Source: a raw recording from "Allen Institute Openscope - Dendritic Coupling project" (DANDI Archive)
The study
Awake, head-fixed mice, free to run on a wheel, watch Gabor-patch sequences and natural movies to which they were habituated; later sessions violate the patterns. A two-photon mesoscope images two depths of visual cortex at once, to ask whether coupling between apical dendrites and cell bodies depends on how well input matches prediction.

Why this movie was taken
It is one excerpt of many such sessions, not chosen for what it shows, so it may be uneventful. Female mouse 621603 (Rbp4-Cre;Camk2a-tTA;Ai93, 174 days old), primary visual cortex; GCaMP6f in layer 5 pyramidal neurons brightens as calcium rises with activity. Left: nominal depth 20 µm, aimed at apical dendrites. Right: 350 µm, aimed at cell bodies. Bright cells may ghost at the same spot in the other panel. Gabor sequences ('fixed' block) run throughout: four 0.3 s images, then 0.3 s blank, every 1.5 s. Surprise sequences: 7.8-12.0 s and 25.9-28.6 s. Mean running speed is 0-1 cm/s. The clip lasts 44.41 s (160 frames, each averaging 3 raw frames at 10.7 Hz, about 0.28 s), blurring fast changes. Motion-corrected and denoised by the authors; fixed contrast set separately per panel, gamma 0.7; panels shrunk; scale not recorded; orientation may be rotated or mirrored.

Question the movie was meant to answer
Does activity in either plane change over time, and does it bear any relation to the regular or surprise sequences or to the other plane?

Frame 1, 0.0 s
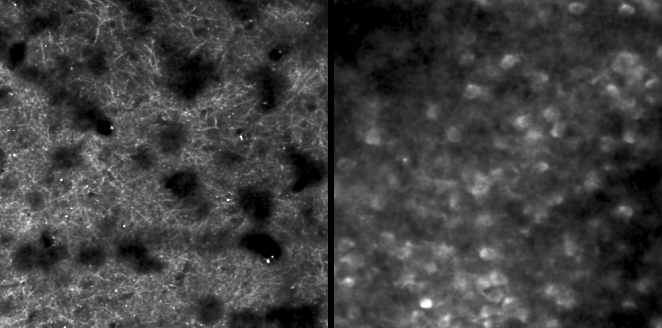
Layer 5 pyramidal neurons span the cortical depth: their somata sit deep, and each sends an apical dendrite up to branch into a tuft near the surface. In other work, basal dendrites receive much of the feedforward drive, while tufts gather feedback and other long-range input. Tuft calcium spikes can promote bursting, and back-propagating spikes can carry somatic activity upward, so the two compartments may couple strongly or weakly. The experiment asks whether that coupling shifts when a learned Gabor sequence is violated.

At the superficial plane, GCaMP6f fills a dense mesh of thin, intersecting processes, mostly tuft branches with perhaps some axons, interrupted by unlabelled gaps that are probably blood vessels. The deep plane holds scattered somata on a hazy glow of out-of-focus neuropil; some appear as rims around darker centres, as expected when the indicator is excluded from the nucleus.

Most somata are dim, consistent with sparse firing, but one near the lower edge is far brighter. It may be active, or it may simply express more indicator or be unhealthy; one frame cannot separate these. No branch can be traced to a particular soma, so any relation between planes must be judged from shared timing. The mouse is nearly still, and the regular sequence is running.

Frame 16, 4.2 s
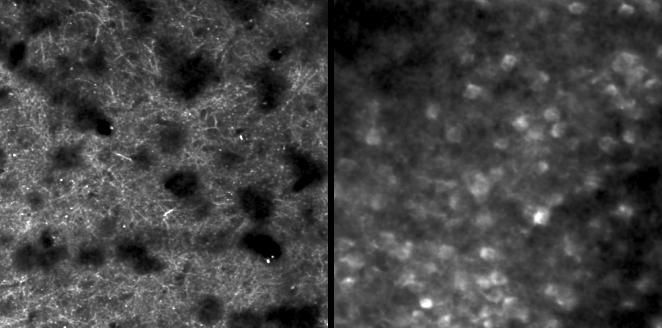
Individual layer 5 neurons fire briefly while most of the population stays near baseline. One soma in the upper central group flares at 2.2 s and has largely dimmed by 2.8 s; another, previously inconspicuous beside the dark lower region, is bright at 4.2 s. GCaMP6f probably reports short bursts of spikes here, followed by calcium clearance. Between them, a thin deep process, probably a dendrite, more than doubles its signal at 3.1 s and fades within a second.

Short tuft segments also light up separately: a curved one beside a dark gap and a thin upper-left branch accompany the first somatic flare, two others appear at 4.2 s with the second, and one at the left edge lights at 3.4 s as a lower-left soma brightens modestly. Confinement to short stretches could mean local dendritic calcium entry, or simply that a longer active branch leaves the focal plane. The tuft segments are thin and laterally displaced from the somata, so they are not same-spot ghosts. Single coincidences cannot show that they share a cell, or that the regular sequence drives them.

The persistently bright lower soma barely changes at its rim, consistent with high baseline fluorescence, but its core is at the display ceiling, where brief transients would be hidden.

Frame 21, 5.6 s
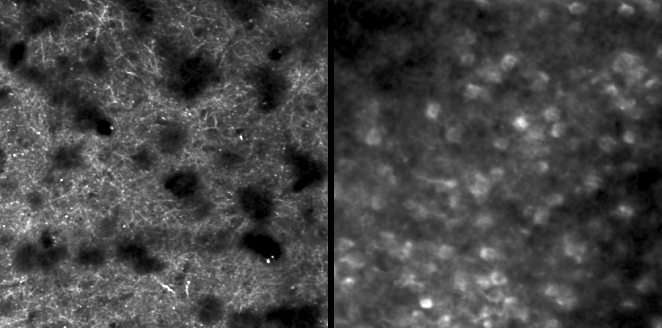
Activity passes among small sets of layer 5 neurons, and some cells return. The soma beside the dark lower region fades to near baseline by about 5.0 s, a decay compatible with GCaMP6f after a short burst. Several processes and somata in the lower-left cluster brighten at about 4.5 s, around the fourth image of a regular sequence; a weaker rise there at 1.4 s had the same phase. The upper central soma that flared at 2.2 s fires again, brightening from 4.7 s, peaking around 5.0-5.3 s and falling at 5.6 s; its longer signal suggests several spikes or repeated bursts. A soma to its left peaks briefly at 5.3 s, and the deep process seen at 3.1 s brightens again at 5.6 s.

In the tuft plane, the thin upper-left branch that lit with the central soma at 2.2 s lights again with it at 5.0 s, so a shared cell becomes more plausible, though common input remains possible. Two adjacent segments near the lower edge also appear together at 5.0 s, strengthen at 5.3 s and weaken together, suggesting sibling branches of one active dendrite. Back-propagation takes milliseconds, so 0.28 s frames cannot order the compartments. All this occurs before the first surprise sequence, so such events do not require a violation.

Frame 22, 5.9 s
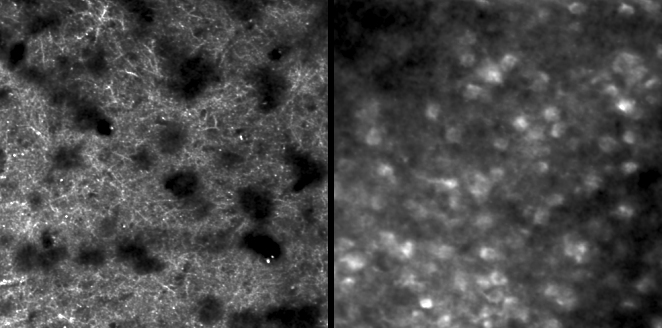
A wider subset of layer 5 neurons now becomes active almost together, on top of a diffuse rise in both planes. Within one frame, somata brighten in the upper central group, near the deep plane's right side, on its left side and in the lower-left cluster, while many neighbours rise little. The glow between cells also increases over most of the deep plane, by about an eighth in one frame, whereas the tuft plane has been brightening more gradually since about 4 s. No lateral shift accompanies this, so dense neuropil activity, from many dendrites and axons at once, probably adds to the selected somata; shared input, visual or internal, would explain both. Counting back from the surprise onset places the burst near the fourth image of a regular sequence, but one occurrence cannot establish stimulus locking.

The deep process now ends in a brighter compact swelling, which could be a junction with its own soma or a dendrite turning along the optical axis.

In the tuft plane, the paired lower segments fade, while short segments at the left edge, lower left and near the lower edge light up and the upper-left ones strengthen. The left-edge segment again brightens with the lower-left soma it accompanied at 3.4 s. Back-propagation or common drive could produce this.

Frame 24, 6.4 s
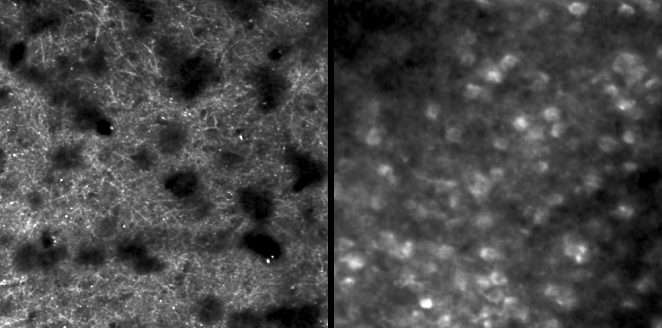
The shared burst of activity begins to subside, but the layer 5 neurons do not fall silent together. The newly recruited upper central soma, the bright right-side soma and one in the lower-left cluster peak at 6.1 s; the right-side cell has roughly halved by 6.4 s, while the upper central one is still close to its peak. Two others, one lower right and one near the top edge, are brightest at 6.4 s, and the central soma that fired at 2.2 and 5.0 s begins to rise again. Clearance of calcium after brief spiking probably explains the decay, with later firing in the others. The decline spans the blank between regular sequences, so loss of visual drive could contribute, but one cycle cannot show this.

The deep process and its swelling fade together, supporting one connected structure. However, no clear soma outline remains, so the swelling may be dendrite turning along the optical axis rather than a cell body.

Tuft activity also wanes: the upper and lower-edge segments fade, and oblique branches on the left, lit from 5.9 s, are dimmer by 6.4 s. The left-edge segment peaks at 6.1 s and fades with the lower-left soma, strengthening that pairing without proving a shared cell.

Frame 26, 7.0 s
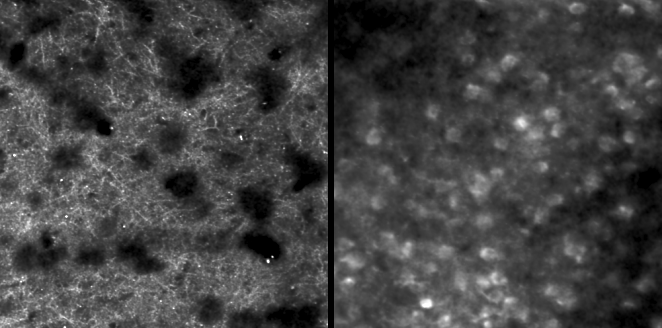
The layer 5 neurons that took part in the recent burst return toward baseline, along with the diffuse glow in both planes, and no comparable group replaces them. The upper central, right-side, left and lower-left somata have dimmed strongly by 6.7-7.0 s. The lower-right cell that was brightest at 6.4 s is already weaker one frame later. Calcium clearance after spiking stops fits this decline.

The central soma that burst at 2.2 and 5.0 s runs against the trend: it peaks again at 6.7 s and stays bright at 7.0 s, probably through renewed firing.

By the stimulus timing, the next regular sequence began near 6.3 s, so the decline continues while its first images are shown. Loss of visual drive during the blank therefore cannot be the whole explanation, although calcium outlasts spiking, and these cells could prefer a later image.

In the tuft plane, the left-edge segment fades and most of the mesh is unchanged. The thin upper-left branch that lit with the central soma's first two bursts responds only faintly to this third, smaller one. If they share a cell, this would fit earlier work in mouse V1, where about 40% of somatic events did not reach the distal tuft (PMC6974354).

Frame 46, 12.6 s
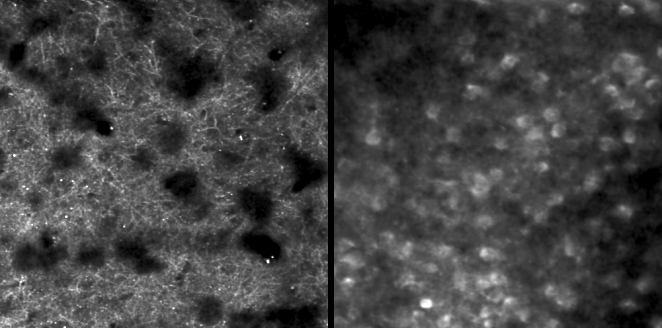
The layer 5 population does not rise broadly during the surprise sequences, but members of the earlier group become active again at different moments. The deep process brightens from 8.1 s and stays elevated, with several peaks, until about 12.0 s. GCaMP6f decay from one burst is unlikely to explain this; renewed firing or sustained dendritic calcium entry is more probable. In the published Gabor design only the fourth image is replaced (PMC10192216), here first at about 8.7 s, so the violation did not start it. A left-side soma rises with it, and the right-side and lower-right somata peak near 9.5 s.

The lower-left soma and the left-edge tuft segment brighten together near 9.0, 10.6 and 12.0 s, each time just after an unexpected fourth image. They also flared together around regular fourth images, so this may be a visual response as much as mismatch.

A long, angled tuft branch near the lower edge lights at 9.5-9.8 s, alongside the right-side and lower-right somata. A curved branch at the lower right then flares at 10.6-11.2 s with a strongly active lower-right corner soma nearby. The planes thus share several events, although common input could align different cells.

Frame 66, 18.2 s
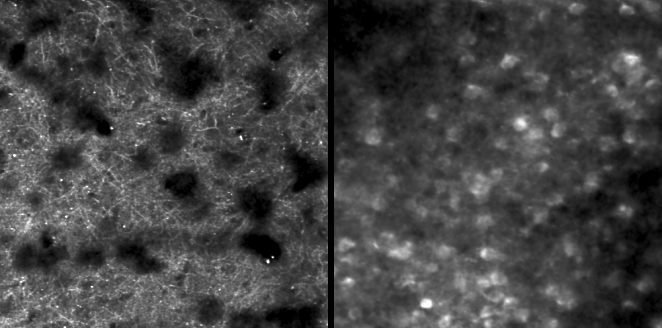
The layer 5 population returns to regular sequences without a broad rebound: at 12.6-14.5 s most neurons stay near baseline, then the repeatedly active central soma fires strongly. It flares from 15.4 to 15.9 s, dims to about a third above baseline by 17.0 s and brightens again at 17.6-18.2 s, so two separate bursts explain its long signal better than one. A thin deep process near the lower somata peaks earlier, at 15.1 s, and largely fades by 15.9 s, which argues against simple coupling to this soma. A right-edge soma also flares at 16.8-17.0 s.

The lower-left cluster brightens at about 15.1 s and more strongly at 18.2 s, as at 1.4, 4.5 and 6.1 s. Each rise starts around the fourth image, with quiet cycles between, which suggests an unreliable stimulus-locked response. A soma in the upper-right group joins at 18.2 s.

The thin upper-left tuft branch lights again at 15.4-15.6 s with the central soma, but hardly responds to its second, weaker burst. Repeated pairing in the larger bursts supports a shared cell, with weaker events failing to spread, though common input is not excluded. A lower-left tuft segment brightens at 17.3 s without a clear somatic counterpart.

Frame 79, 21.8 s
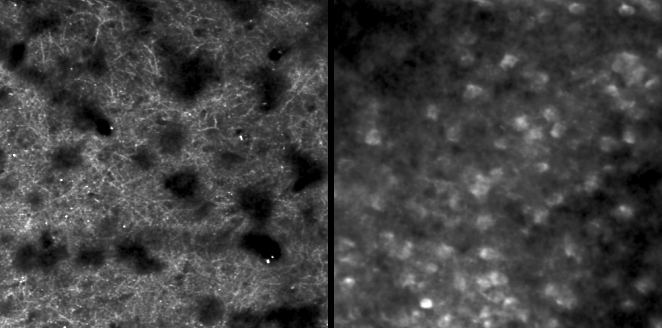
The layer 5 neurons recruited around 18.2 s fall back, and activity briefly moves to other cells. The lower-left cluster and upper-right soma are dimmer at 18.7 s, and the central soma declines more gradually through 20.1 s, consistent with calcium clearing as its firing ends. Two somata near the lower edge peak instead at 18.7 s and fade by 19.3-20.1 s, and a soma beside the dark lower region brightens at 20.7-21.2 s and dims by 21.8 s, probably after short bursts.

The lower-left cluster brightens again, weakly, at 19.3 s and at 20.9 s, in the third-to-fourth image part of both sequences, so its responses now span three consecutive cycles with very different strength. This favours visual drive that is strongly modulated from cycle to cycle. The upper-right soma does not return, so its single flare shows no such relation.

Two tuft segments near the lower edge light up together at 19.0-19.3 s and are nearly gone by 19.8 s. The lower-edge somata peak one frame before this, so a shared cell is possible but rests on one coincidence. By 21.8 s both planes are largely quiet.

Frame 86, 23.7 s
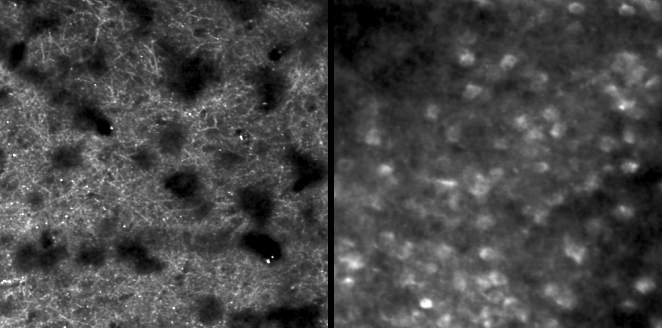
The layer 5 neurons stay mostly quiet until a selected group becomes active together. Through 23.2 s most somata hold near baseline; a few begin to rise at 23.5 s, and by 23.7 s a left-side soma, the lower-left soma, one in the upper central group and several on the right are bright, while many neighbours are not. The left, lower-left, lower-right and two right-side somata and the central deep process match the 5.9 s event, suggesting a recurring ensemble with partly shared input; the upper central participant is a different cell. The diffuse glow rises in both planes as well, as it did then. Both bursts reach their height near the fourth image, but the first rise here precedes it, and intervening cycles recruited only a few members, so any visual drive is unreliable or gated by internal state.

The process brightens at 22.9 s and again at 23.7 s, so it can be active without the group.

In the tuft plane, an upper-left segment flashes around 22.3 s without a clear somatic counterpart, whereas the left-edge one again joins the lower-left soma. Common input or back-propagation could explain that match. No surprise has intervened, so violation is not needed.

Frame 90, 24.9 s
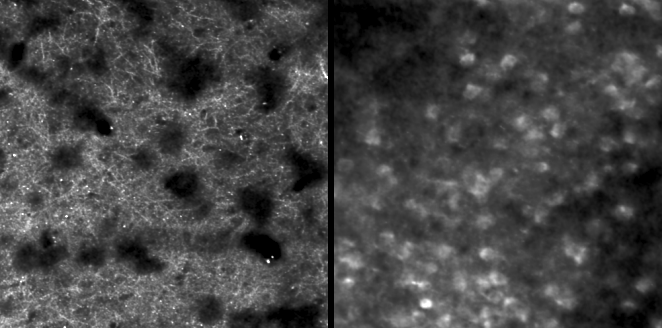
The recruited layer 5 group peaks and then fades over about a second, before any surprise begins at 25.9 s. An upper central soma, already rising at 23.7 s, flares strongly at 24.0 s, stays bright through 24.3 s and has lost about two-thirds of its signal by 24.9 s. A right-side soma beside the dark region and one in the central cluster also peak at 24.0 s, the lower-left soma holds to 24.3 s, and the lower-right one peaks only at 24.6 s. This spread of peaks fits brief bursts in cells that share an onset but not an end, followed by calcium clearance. The peak spans roughly the fourth image and early blank, so a visual contribution remains possible.

The central deep process fades over the same frames, but another thin process near the lower edge is brightest at 24.6 s. A patch between two upper somata brightens at 24.3-24.6 s at the place of the upper central cell that joined the 5.9 s burst, so that cell probably joins late and weakly.

In the tuft plane, the left-edge segment dims with the lower-left soma, supporting their pairing. A right-edge segment is bright at 24.6-24.9 s and fades by 25.4 s. It coincides with the lower-edge deep process, but one coincidence cannot link them.

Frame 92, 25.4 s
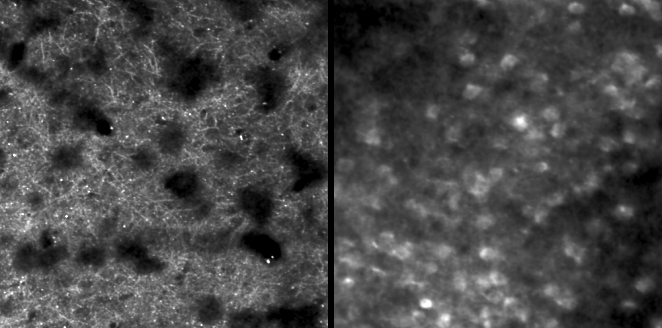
Layer 5 activity rises again within two seconds, but in a different pattern from the preceding group burst. A soma in the central cluster, the one that fired in several earlier bursts, starts to brighten at 25.1 s and flares by 25.4 s. At the same moment the lower-left cluster lights up, including two short, thin processes that may be branches of one dendrite or co-active neighbours, and the diffuse glow increases across most of both planes. The core cells of the 23.7 s burst do not join and continue to fade. A shared input that favours other cells, together with dense neuropil activity, explains this better than isolated firing of one soma.

The frame falls around the fourth image of the last regular sequence. That is the phase at which the lower-left cluster rose in several earlier cycles, which supports weak, variable stimulus locking in that cluster. The core group's absence shows that its own bursts do not follow this image reliably. All this precedes the surprise.

The lower-edge deep process fades from 24.9 s onward, as does the right-edge tuft segment; their similar decline makes a link slightly more plausible. The thin upper-left tuft branch that lit with earlier central bursts rises only modestly here.

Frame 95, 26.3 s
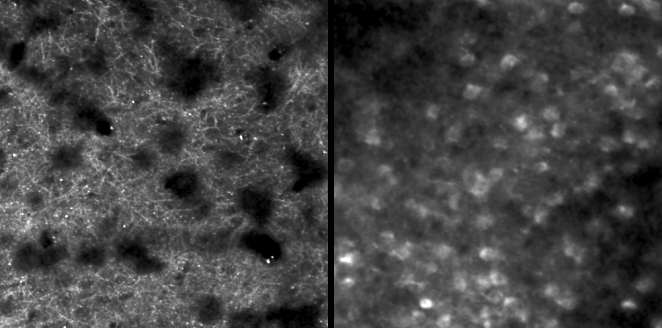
As the surprise block opens, the layer 5 population does not respond together. Instead, a few neurons finish or begin separate bursts. The central soma peaks at 25.7 s and declines by 26.3 s as calcium clears, and the diffuse glow falls back in both planes. A lower-right corner soma and one at the right edge rise at 25.7 s, during the blank before the surprise, and peak near 26.0 s, so the violation cannot have started them. A left-edge soma flares after onset, faintly at 26.0 s and strongly at 26.3 s. In the published Gabor design only the fourth image is unexpected (PMC10192216); if that holds here, the mismatch has not yet appeared.

The lower-left deep processes brighten further at 25.7 s together with a streak along the adjoining soma cluster, then all fade. The upper process lines up with that streak, favouring one dendrite passing or joining a cluster cell, although common input remains possible.

The tuft mesh shows no extended branch event. The lower-right corner soma flared at 10.9 s together with a nearby curved tuft branch, but that branch stays dark now. Either the two are separate cells that coincided once, or a somatic burst need not invade that branch.

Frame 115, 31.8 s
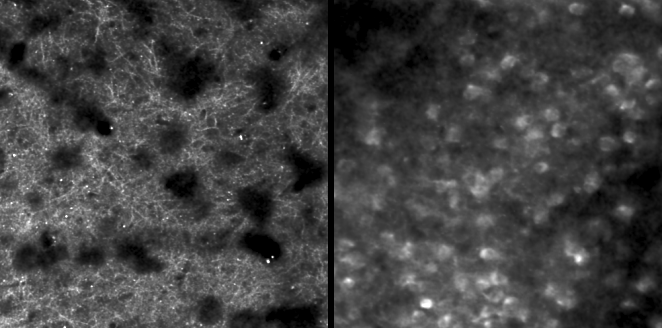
The violation does not recruit a broad layer 5 response; small sets of neurons keep firing in turn. The left-edge soma that flared at 26.3 s is near baseline by 27.1 s. At 26.8 s, around the first unexpected fourth image if only that image differs, the central soma flashes for one frame, a soma at the lower edge flares and one bordering the dark lower region brightens modestly. The central and border cells also fired during regular sequences, and the lower-edge cell was already rising a frame earlier, so this is not clear mismatch signalling.

Just after the second unexpected image, at 28.8-29.0 s, one cell in the lower-left cluster flares, the lower-left soma rises modestly and both planes glow slightly. Left-side tuft segments that were active with this cluster cell at 5.9 s light again with it, a repeated pairing compatible with one cell or common input. The cluster's timing matches its flares in regular cycles, including a weaker one at 30.2 s, so it looks visual rather than surprise-specific.

A lower-right soma flares at 31.8 s while its neighbours hold steady, and the thin process beside the central cluster is rising then, suggesting renewed dendritic calcium entry.

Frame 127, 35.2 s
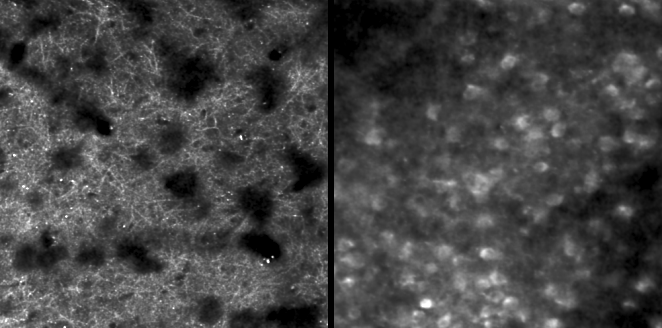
Layer 5 neurons mostly fire singly as the regular sequences run, but part of the earlier group reappears. The lower-right soma peaks at 32.1 s, when the central deep process and the left-side soma brighten with it; the other core cells stay quiet. All three subside by 33.5 s, as calcium clears. Another cell, nearer the lower-right corner, flares at 34.1-34.4 s and is fading at 34.6 s. The central soma flashes at 34.6 s, and a right-edge soma peaks at 34.9 s and is still bright at 35.2 s, while the process begins to rise again.

Counting from the sequence timing, these flares fall at different phases: the blank and first image, the third to fourth image, the blank, then the first image. None of these cells shows a consistent rhythm here, so internally driven firing is plausible for them.

In the tuft plane, short segments at the lower left light up at 32.7-33.0 s and are gone by 33.5 s, exactly as a soma at the deep plane's lower edge flares. That soma also flared at 26.8 s without these segments, so the match could be chance, common input, or a cell whose bursts do not always reach the tuft.

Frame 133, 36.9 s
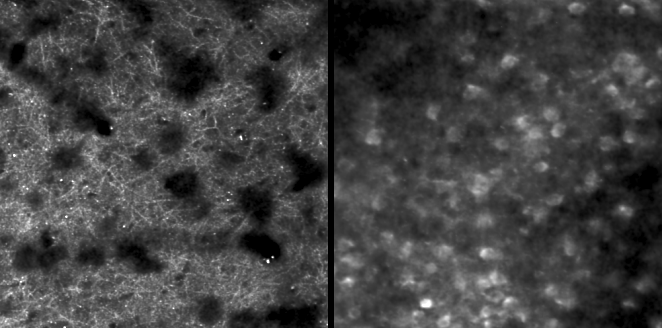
The layer 5 population settles toward baseline after a short run of somatic and dendritic activity. A lower-right soma flares at 35.5 s, is still bright at 35.8 s and has lost about half its signal at 36.0 s, which suggests a short burst of spikes followed by calcium clearance. The right-edge soma and the lower-right corner cell also dim by 36.9 s, with no comparable group replacing them.

The thin process beside the central cluster, elevated since 35.2 s, peaks at 35.8 s, remains visible at 36.0 s and fades by 36.9 s. The adjoining cluster holds nearly steady, so this may be a dendrite whose own soma lies elsewhere. Its peak falls near the start of the fourth image, whereas it peaked at 32.1 s during a first image, which gives no support for a fixed stimulus phase.

The lower-left soma and the left-edge tuft segment brighten together again at 35.8-36.3 s, around the fourth image and the following blank. They have now paired in several cycles, which makes a shared cell or a strong common input likely. No extended tuft branch matches the lower-right flare. The two planes are thus linked for one pair while remaining loosely related elsewhere.

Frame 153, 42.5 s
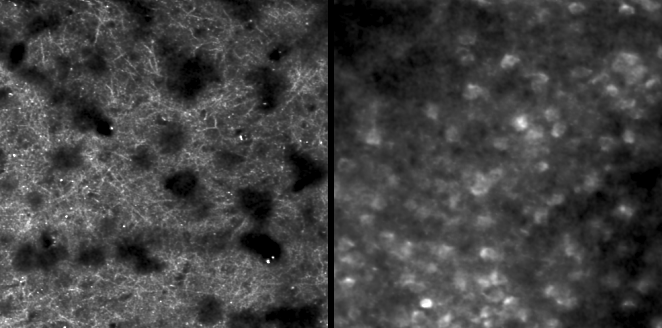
An extended tuft event appears without a clear somatic partner. At 37.4-37.7 s a long, oblique superficial branch lights up along with a fainter line running nearly parallel to it, and both are almost gone by 38.3 s. Their common timing suggests sibling dendrites of one cell, although co-active neighbours or an axon are possible. No imaged soma flares with them. In earlier work in mouse V1 almost all tuft events were also visible in the soma (PMC6974354), so a soma outside this plane or field is more likely than an isolated tuft spike.

At 38.8 s, with that branch quiet, a lower-right soma and the thin process beside the central cluster brighten together, as at 32.1 s. The lower-left soma and the left-edge tuft segment follow at 39.1 s, so much of the recurring group takes part without a broad burst. All have largely subsided by 39.7 s. The process peaked two cycles earlier, at 35.8 s, but is not bright near the same phase at 40.5 s.

A left-edge soma flares at 40.8-41.1 s. The central soma brightens in steps from 40.5 to 42.5 s, probably through repeated spiking across more than one cycle, but its upper-left tuft partner stays dark during these smaller events.

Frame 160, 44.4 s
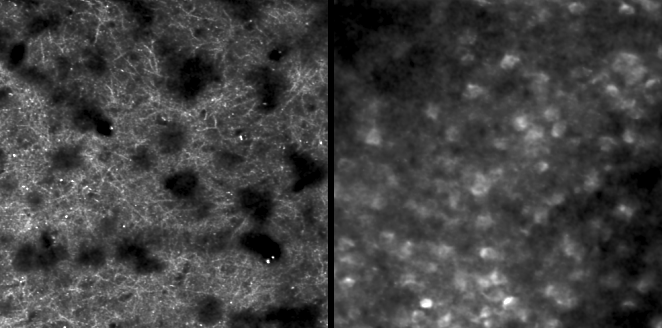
The layer 5 neurons end the clip as they spent most of it, with small sets of cells firing in turn. The central soma is fading at 42.7 s and near baseline by 43.6 s, as expected once spiking stops and calcium clears. A right-edge soma brightens at 43.6-43.9 s, a soma left of centre flares at 43.9 s, and one near the lower edge, also active at 18.7 and 38.3 s, flares abruptly at 44.1 s and is weaker at 44.4 s. The last flare falls near the first or second image, but its earlier ones fell at other phases, so no tuning is shown.

The tuft mesh shows at most a tiny flash at 44.1 s and no extended branch event, so these bursts have no clear superficial counterpart.

Across the clip, most cells follow neither regular nor surprise sequences consistently, but the lower-left deep cluster rises weakly and variably around the fourth image and blank. Neither plane shows a general surprise response. Two soma-tuft pairs recur, the lower-left soma with the left-edge segment and the central soma with an upper-left branch, and the planes brighten together overall. Shared cells or common input could explain this, and untraced cells leave coupling strength unresolved.

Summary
Layer 5 pyramidal neurons join deep somata to superficial tufts through apical dendrites. In other work, basal dendrites receive much of the feedforward drive and tufts gather feedback; back-propagating spikes and tuft calcium spikes can couple the two. Here GCaMP6f reports mostly sparse activity: single somata brighten for about a second, probably during short bursts, then calcium clears. One central soma fired repeatedly, at 2.2, 5.0, 6.7, 15.4-15.9, 17.9 and 25.7 s and in smaller events up to 42.5 s.

Two wider group events, at 5.9-6.4 s and 23.7-24.3 s, fell outside the surprise blocks and came with a diffuse rise in both planes; a third diffuse rise at 25.4 s recruited different cells. Members of the group also fired in smaller sets, for example at 8-12, 32.1 and 38.8 s. Tuft segments flashed briefly, and extended branches lit at 9.5 and 37.4-37.7 s. One lower soma remained bright throughout, suggesting high indicator level or poor health, though its display is saturated.

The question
The movie answers partly. Activity clearly changes in both planes. The deep plane bears a weak relation to the sequences: the lower-left cluster and its surroundings rise around the fourth image and blank, with a period of about 1.5 s, but strongly in only some cycles (4.5, 6.1, 18.2, 25.7, 28.8 s). The tuft plane shows little such locking. Surprise sequences gave no larger average response than regular ones. The lower-left soma brightened after four of five unexpected fourth images and about four of 24 regular ones, but it was picked out afterwards from many cells, so this is only a lead. The deep process active at 8.1-12.0 s began before the first unexpected image.

The planes are related: their overall brightness rises and falls together, and two soma-tuft pairs recur, while other tuft events, including 37.4 s, had no somatic partner. Same-spot crosstalk is too weak to explain the pairs, but untraced cells, five surprise sequences and 0.28 s frames leave coupling strength, and any effect of surprise on it, unresolved.

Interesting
1. The group is probably a recurring ensemble. Five somata and one deep process are active at the same places at 5.9-6.4 and 23.7-24.6 s, and they stay correlated when both bursts are left out. This could reflect shared input or internal state. Good confidence in recurrence, low in its cause. Test: compare longer extracted traces with shuffled controls, and with pupil and running.

2. Two soma-tuft pairs recur. The lower-left soma and left-edge segment brighten together near 6.1, 9, 10.6, 12.0, 24.0, 28.8, 36.0 and 39.1 s. The central soma and upper-left branch pair in strong bursts at 2.2, 5.0 and 15.6 s, but barely at 6.7, 17.9, 26.8 or 42.5 s. This resembles earlier V1 work in which about 40% of somatic events failed to reach the tuft (PMC6974354). Moderate confidence in pairing, low that each pair is one cell. Test: trace both in a volume stack from sparsely labelled tissue.

3. Near-parallel tuft branches lit together at 37.4-37.7 s without a somatic flare. A soma outside the imaged plane is most likely, since isolated tuft events were rare in that work; a local tuft spike or axons remain possible. Low confidence. Test: faster imaging of a traced cell, with local block of dendritic calcium channels or NMDA receptors.

